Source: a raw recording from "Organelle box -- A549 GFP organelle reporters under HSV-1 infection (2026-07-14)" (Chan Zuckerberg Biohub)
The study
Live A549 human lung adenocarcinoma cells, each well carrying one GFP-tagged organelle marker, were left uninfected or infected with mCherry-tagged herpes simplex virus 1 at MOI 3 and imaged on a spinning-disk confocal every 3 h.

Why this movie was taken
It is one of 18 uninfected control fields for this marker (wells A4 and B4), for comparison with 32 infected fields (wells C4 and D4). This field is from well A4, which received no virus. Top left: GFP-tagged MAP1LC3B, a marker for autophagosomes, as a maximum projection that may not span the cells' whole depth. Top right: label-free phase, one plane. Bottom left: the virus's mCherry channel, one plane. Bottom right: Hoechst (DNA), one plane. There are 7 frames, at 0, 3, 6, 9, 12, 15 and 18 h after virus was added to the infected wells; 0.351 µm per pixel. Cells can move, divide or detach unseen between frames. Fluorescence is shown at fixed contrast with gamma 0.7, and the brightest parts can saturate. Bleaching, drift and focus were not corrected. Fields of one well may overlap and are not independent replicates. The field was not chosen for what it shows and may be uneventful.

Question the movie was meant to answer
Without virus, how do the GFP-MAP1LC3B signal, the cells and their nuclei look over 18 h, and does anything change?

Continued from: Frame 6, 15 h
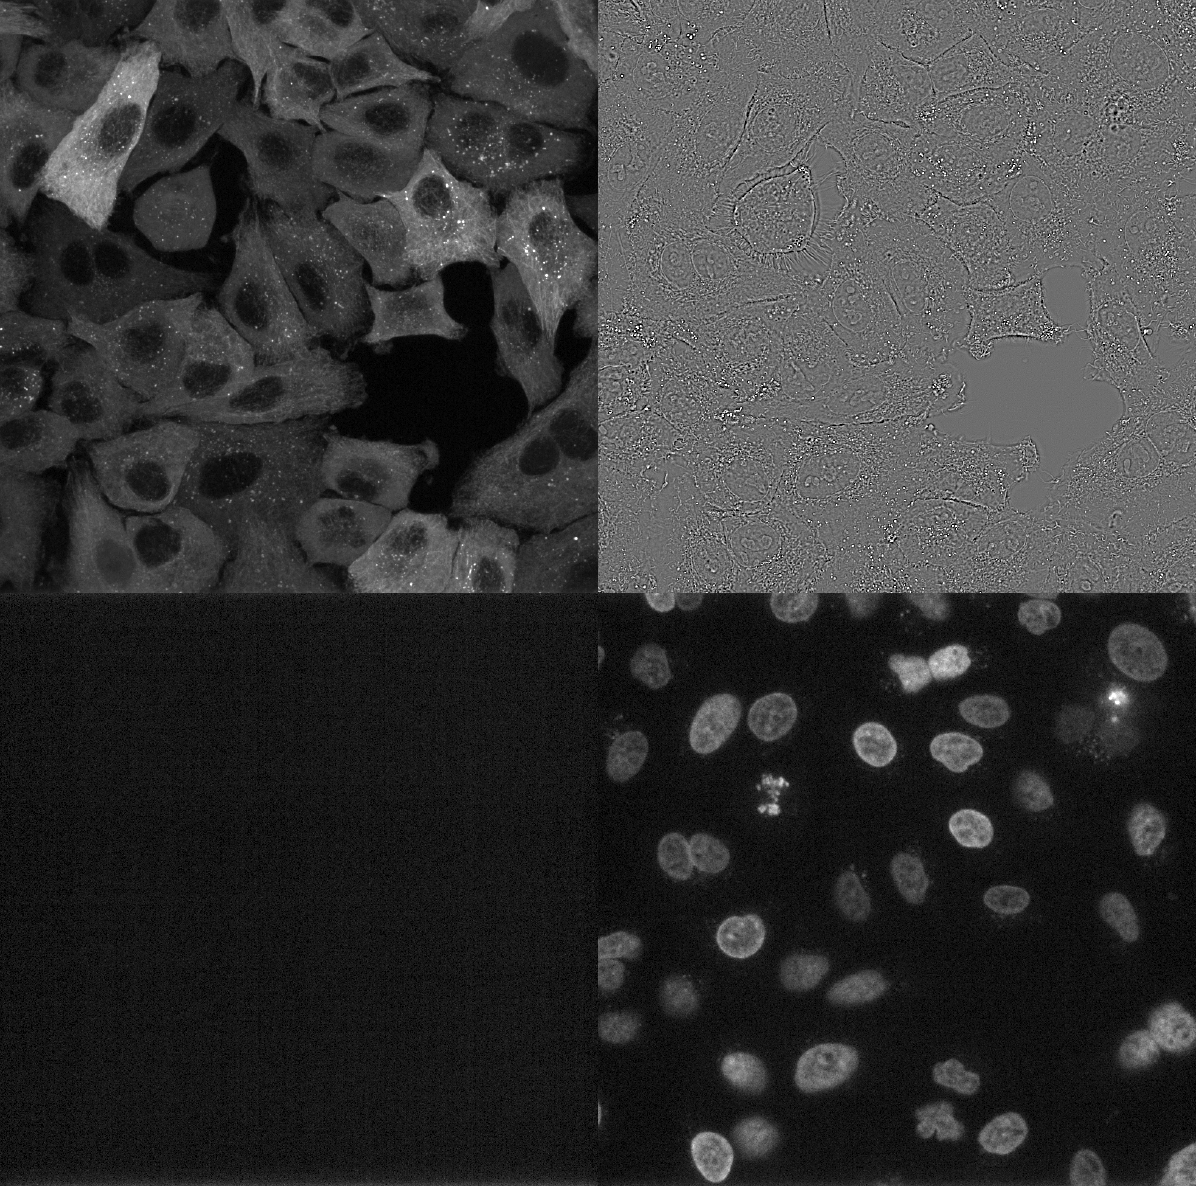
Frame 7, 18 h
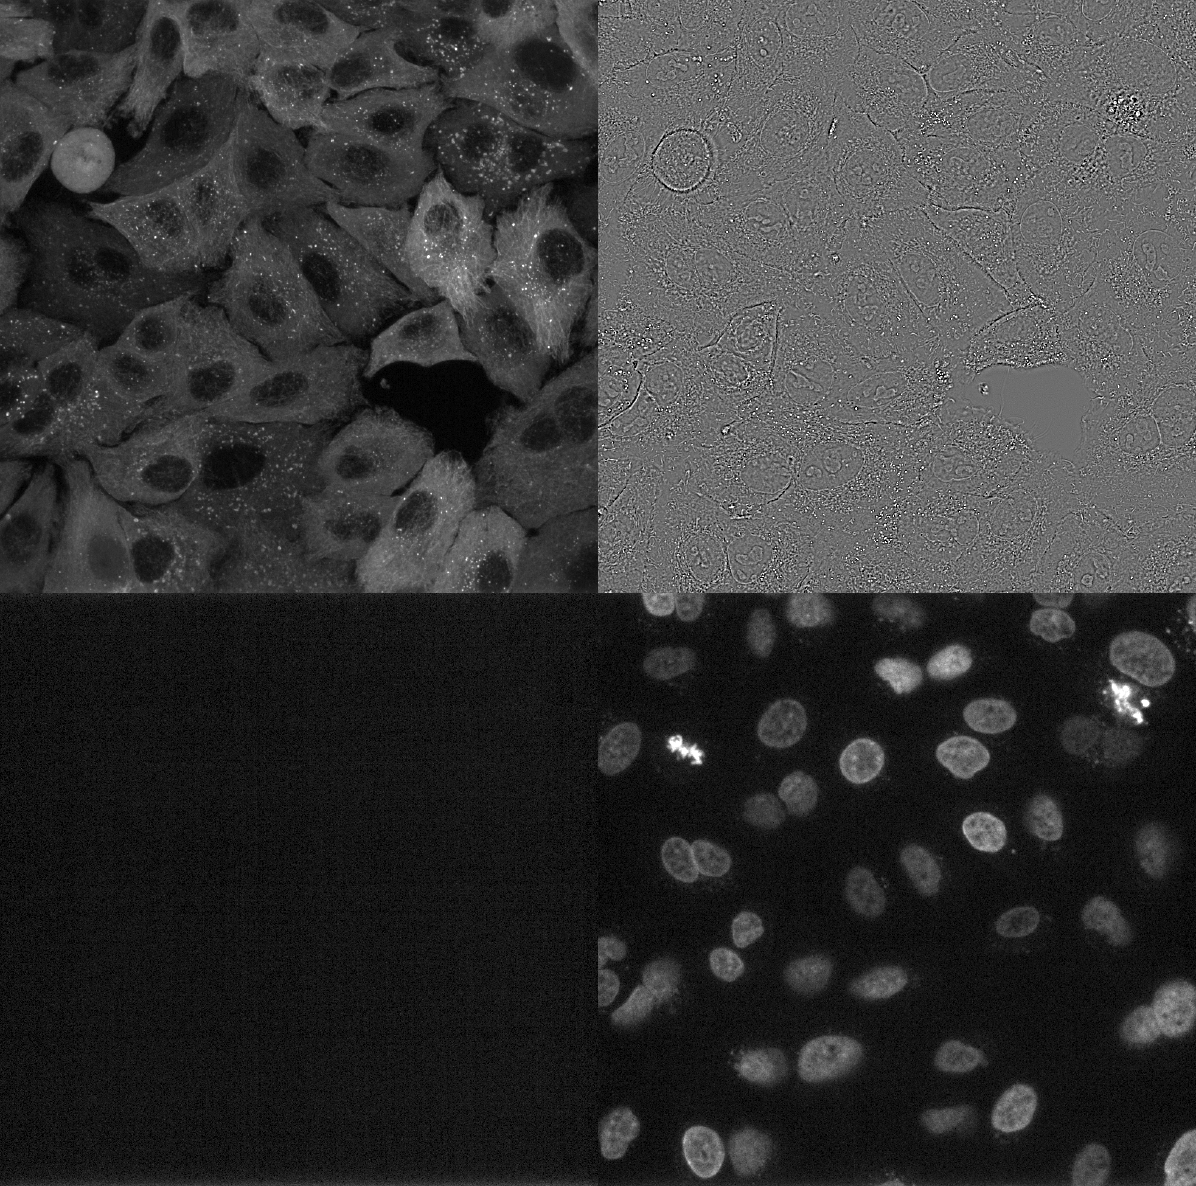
The virus-free culture is still dividing and filling open space; only about 6% of the field is cell-free. The bright LC3 cell at upper left has rounded into mitosis: its interphase nucleus has become a compact, irregular chromosome bar, fitting late prometaphase or metaphase. LC3 fills the cell without a distinct fibrous network, and the smooth outline argues against apoptosis. The mitotic cell from 15 h has flattened and now contains two interphase nuclei and LC3 puncta, so it left mitosis; no clear boundary separates the nuclei, leaving cytokinesis unresolved. On the left, one nucleus has been replaced by two smaller ones, probably an unseen division. Cells bordering the gap have spread into it.

LC3 puncta are modestly more numerous than at 15 h, including in the binucleate cell near the corpse, but still no denser than at 0 h. Crowding or nutrient depletion might favour this, but slower clearance or focus could also contribute. The corpse's DNA, brighter and more extended, perhaps from focus, now lies within the large-nucleus neighbour's outline, over an LC3-poor patch bordered by puncta. That neighbour may have engulfed it, or the corpse may press on its surface. The puncta-rich binucleate cell is not the likely engulfer.

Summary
These virus-free A549 cells ran basal autophagy while spreading, migrating and dividing. LC3 stayed mostly diffuse in the cytosol, with puncta (probably autophagosomes) and, in some bright cells, a fibrous pattern that was probably microtubules. One cell was dying at 0 h. By 3 h its DNA had collapsed into compact balls, and its remains lay among living cells to the end, shifting from one cell's territory to the next. Small blebbed cells flattened by 6 h, so their blebbing was reversible.

Divisions clustered from 9 h: a metaphase cell and a separating pair at 9 h, more pairs at 12 h, and new mitoses at 15 and 18 h. Spread daughters with interphase nuclei followed several of them. Visible nuclei rose from roughly 30 to 50 by 18 h, mainly through division, though migration into the field and better focus contributed. Cell-free area fell from about 50% to 6% of the field. LC3 puncta were densest at 0 h, fell by about half by 9 h and recovered modestly at 18 h. Fibrous LC3 was most prominent over the first 6 h.

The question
The movie answers partly. It is clear about growth: without virus, the cells spread and multiply (0, 9, 15, 18 h), their nuclei mostly remain smooth ovals except in mitosis or just after it, and the only clear death was already under way at 0 h. The mCherry channel stays blank in all frames.

LC3 does change without virus. An automated count gave about 36 puncta per 1000 µm² of cell at 0 h, 25 at 3 h, 18 at 9 h and 23 at 18 h. Two other uninfected fields, one from each control well, also fell early and rose slightly at the end, so an infected field should be compared with controls at the same time rather than with its own 0 h frame. Settling after handling might explain the fall. Puncta were few in the round mitotic cells at 9 and 18 h, while the mitotic cell at 15 h kept some. Spreading dilutes puncta, focus varied, and LC3 alone cannot separate formation from clearance, so autophagic flux is not answered. Three fields do not establish a well-wide rate.

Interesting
1. Two separate blebbed cells on the left at 0 h appear to become one cell with two abutting nuclei from 6 to 18 h. Persistence makes fusion more plausible, which would matter because HSV-1 can form syncytia, but tight overlap or mistaken identity remains possible. Confidence is low to moderate. A membrane label, mixed-colour cells and imaging every few minutes would test it.

2. The mitotic cell with scattered chromosomes at 15 h has two nuclei without a clear boundary at 18 h. It may have missegregated chromosomes or failed cytokinesis, though late abscission is equally possible. Confidence is low. Labelled histone and membrane, followed for longer, would decide.

3. The corpse overlaps one cell at 9 and 12 h, straddles the border at 15 h and lies within the large-nucleus neighbour's outline at 18 h, over an LC3-poor patch bordered by puncta. This argues against lasting engulfment by the puncta-rich binucleate cell beside it. The neighbour may have taken it up, perhaps by LC3-associated phagocytosis, or the corpse may be resting on its surface. Confidence is low. Z-stacks, lysosome labels and ATG16L1 mutants lacking the WD40 domain, which LC3 recruitment during cell engulfment needs (PMC5813257), would test it.

